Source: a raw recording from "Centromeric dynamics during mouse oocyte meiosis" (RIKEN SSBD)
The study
The authors film mouse oocytes in meiosis by confocal time-lapse to study SUMO, PIAS ligases, Sgo2 and PP2A at centromeres, and centromeric cohesion. Other recordings listed show Sgo2-/- oocytes, or oocytes expressing CENP-C fused to PIAS1 or to its dominant-negative form.

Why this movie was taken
It is one of many raw recordings, apparently a Sgo2+/+ reference with CENP-C carrying no ligase (this role is inferred). It is one of two recordings in its session, probably consecutive parts. Left: fluorescence, maximum projection of 21 planes 1.2 µm apart; green is mNeonGreen-CENP-C, which targets kinetochores, and magenta is H2B-mCherry (chromosomes). Right: transmitted light, middle plane only. Field 30 µm, 0.068 µm per pixel. Only 3 frames, about 1.8 min apart, from 0 to 3.592 min; the stage at the first frame is not recorded. Projection hides depth, so overlapping spots may lie at different heights. Whole-field jumps are probably the microscope re-centring. Images are smoothed, gamma 0.8, with contrast fixed per channel for this movie; bleaching is uncorrected. The recording was not chosen for what it shows and may be uneventful.

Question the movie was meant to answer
How are kinetochores and chromosomes arranged in a Sgo2+/+ oocyte, and does anything change over these few minutes?

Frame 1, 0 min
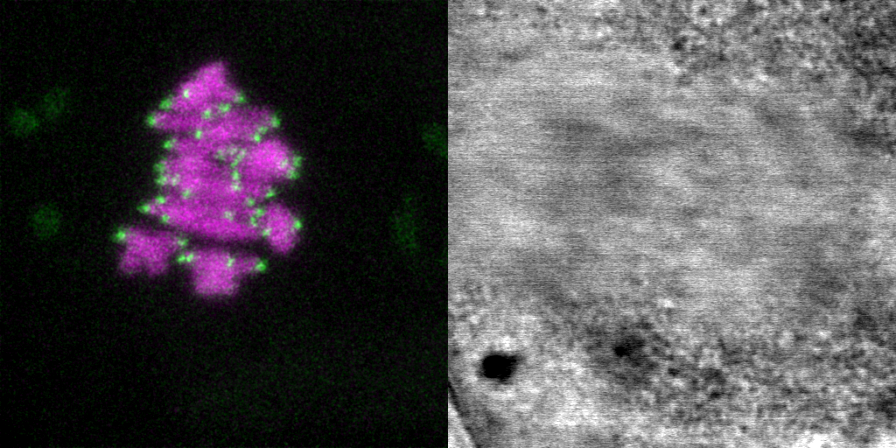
This is a mouse oocyte in meiosis, most likely prometaphase to metaphase I, with its homologous chromosomes still joined as bivalents. H2B marks the chromatin and CENP-C the inner kinetochores. Mouse chromosomes are telocentric, so each homologue carries its centromere at one end. In meiosis I its two sister kinetochores normally act as one unit, while crossovers and arm cohesion hold the homologues together against spindle pull. From other work, separase cleaves Rec8 cohesin on the arms at anaphase I, while Sgo2 brings PP2A to the centromeres to keep Rec8 there uncleavable, so sisters stay paired until meiosis II. This oocyte has Sgo2, and its CENP-C apparently carries no ligase, so it should show the undisturbed arrangement.

Many CENP-C foci sit on the two opposite flanks of the chromosome mass, with chromatin stretched between them, as expected if homologous kinetochores are pulled toward opposite poles. The two bivalents at one end of the plate show this best, with kinetochores at their tips and chromatin bulging aside. The spindle axis therefore probably runs across the plate, within the granule-poor zone seen in transmitted light. The plate is uneven, and foci in its middle may be tilted bivalents overlapped by projection. Some closely spaced foci could be sister kinetochores. No homologues have visibly separated.

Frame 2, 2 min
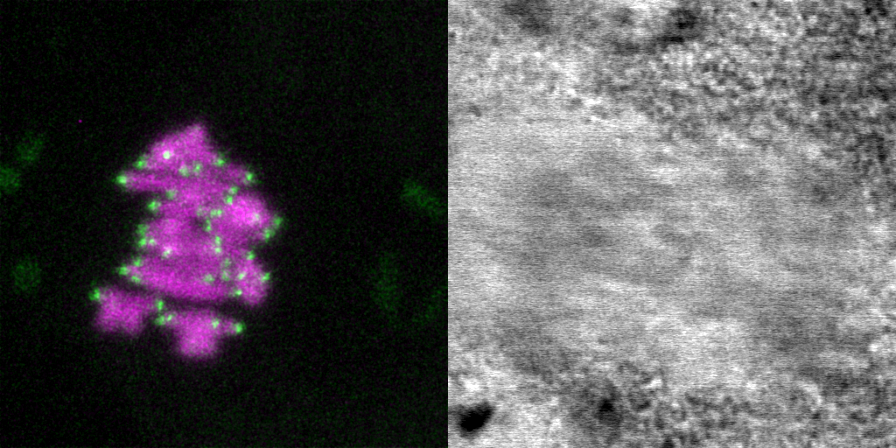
The oocyte still holds its homologues together, with bivalents under pull from both poles and no sign of anaphase in these 1.8 min. The two bivalents at the end of the plate keep their shape, and the CENP-C foci on opposite sides of each stay about 4 to 5 µm apart, so stretching force and arm cohesion appear balanced. The chromosomes shifted together with the cytoplasmic granules, so that displacement is re-centring or whole-cell drift, not spindle movement.

Within the plate there are only small local movements. Relative to its neighbours, the chromosome on one flank near the end bivalents shifted roughly half a micrometre towards the rest of the plate. Its outer CENP-C focus moved with it, and foci beside it and in the middle rearranged slightly. Kinetochore microtubules probably cause this by small adjustments of position or tilt, though rotation in depth could contribute. With two time points, oscillation cannot be told from directed congression.

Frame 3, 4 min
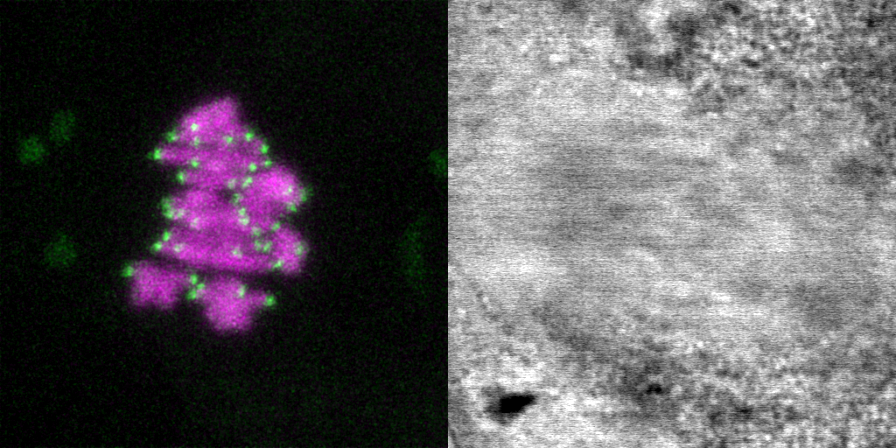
The oocyte still holds its homologues together under tension 3.6 min into the recording, but one bivalent now appears to slide along the spindle axis as a unit. Near the end of the plate furthest from the end bivalents, an outermost CENP-C focus moved about 1 µm inward and the chromatin behind it followed by the same amount. A focus across the chromatin from it moved about as far in the same direction, so the two stayed about 4.5 to 4.7 µm apart. If they are one bivalent's two kinetochores, as their shared motion suggests, neither tilting in depth nor loss of stretch fits well. More likely the kinetochore fibres toward one pole shortened while those toward the other lengthened. This brought the bivalent closer to the plate's midline. A neighbouring pair of foci moved the same way by roughly 0.4 to 0.5 µm, also keeping its spacing.

Other movements look less directed. On the opposite flank, nearer the end bivalents, one focus of a cluster moved inward by roughly 0.7 µm, after moving slightly outward before. The flank chromosome noted earlier moved back outward along the spindle axis by about 0.4 µm. Microtubule adjustment or tilting could explain either. The sliding bivalent could be congressing or in one phase of an oscillation. The end bivalents keep their spans of about 4 and 5 µm, and most whole-field displacement is again shared with the cytoplasm.

No anaphase occurs, so Sgo2's protection of centromeric cohesin is not tested here.

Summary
In this mouse oocyte, probably in late prometaphase or metaphase I, spindle microtubules appear to pull homologous kinetochores toward opposite poles. Crossovers and arm cohesion resist that pull and hold each bivalent together. At 0 min about 40 CENP-C foci can be counted, many on opposite flanks of the chromosome mass; 20 bivalents with fused sister kinetochores would give 40. The two end bivalents show the arrangement best, with kinetochores at their tips and H2B-marked chromatin between.

By 1.8 min most displacement is shared with the cytoplasm, so it is drift or re-centring. The end bivalents stay stretched, their opposite kinetochores about 4 and 5 µm apart, while a flank chromosome shifts inward by about half a micrometre. Between 1.8 and 3.6 min, two foci far from the end bivalents, probably one bivalent's two kinetochores, move about 1 µm in the same direction with the chromatin and keep their 4.5 to 4.7 µm spacing. A neighbouring pair follows by less. The bivalent therefore seems to slide along the spindle, probably as kinetochore fibres shorten on one side and lengthen on the other. Meanwhile the flank chromosome returns by about 0.4 µm. No homologues separate, so the oocyte remains before anaphase I throughout. Separase cleavage of cohesin and its restraint by Sgo2–PP2A are known from other work (PMC5612927) and are not seen here.

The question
The movie answers this partly. Bivalents form an uneven plate, with kinetochores mostly on its two flanks and chromatin between, and this arrangement holds over 3.6 min. Within it, one bivalent shifts about 1 µm and others move less; three time points cannot separate oscillation from congression. Projection prevents pairing most central foci reliably. In another Sgo2+/+ oocyte of the series, homologues visibly part within about 4 min at anaphase I, so such a separation would have been seen here. That oocyte's own three-frame recording appears to precede its long one directly, and its anaphase came about 410 min later. This oocyte may likewise have been hours from anaphase, but that is a guess. In other work, bivalents still orient correctly without Sgo2 and the defect appears at anaphase I (PMC5612927). These minutes therefore cannot show what Sgo2 contributes. The genotype is recorded as Sgo2+/+; the oocyte's role as a reference is inferred.

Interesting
First, faint patches in the CENP-C channel lie on both sides of the chromosomes, roughly 24 to 27 µm apart, and move with them in every frame. The H2B channel shows nothing above background there, so bleed-through from H2B is unlikely. The other Sgo2+/+ oocyte has similar faint arcs on both sides of its chromosomes, roughly toward the sides to which its homologues later part. They could be microtubule-organising centres at broad spindle poles, seen by weak CENP-C association or autofluorescence; their identity is uncertain. Pericentrin and tubulin staining, plus an oocyte without mNeonGreen, would test this.

Second, one end bivalent stays about 5 µm nearer one pole than its neighbour. The offset is clear in projection and suggests incomplete alignment, though its cause is unknown. Longer three-dimensional imaging with a microtubule label and Mad2 would show whether it congresses and whether its attachments are stable.

Third, the more central end bivalent has two CENP-C foci on each side: about 1.6 to 2.1 µm apart on one, and about 0.4 µm rising to 0.75 µm on the other. They could be partly separated sister kinetochores, although sisters in young mouse oocytes usually appear as one spot (PMC4755749). The wider pair could equally include a neighbour's kinetochore. My confidence is low. Finer depth sampling and comparison with Sgo2-/- oocytes would help.

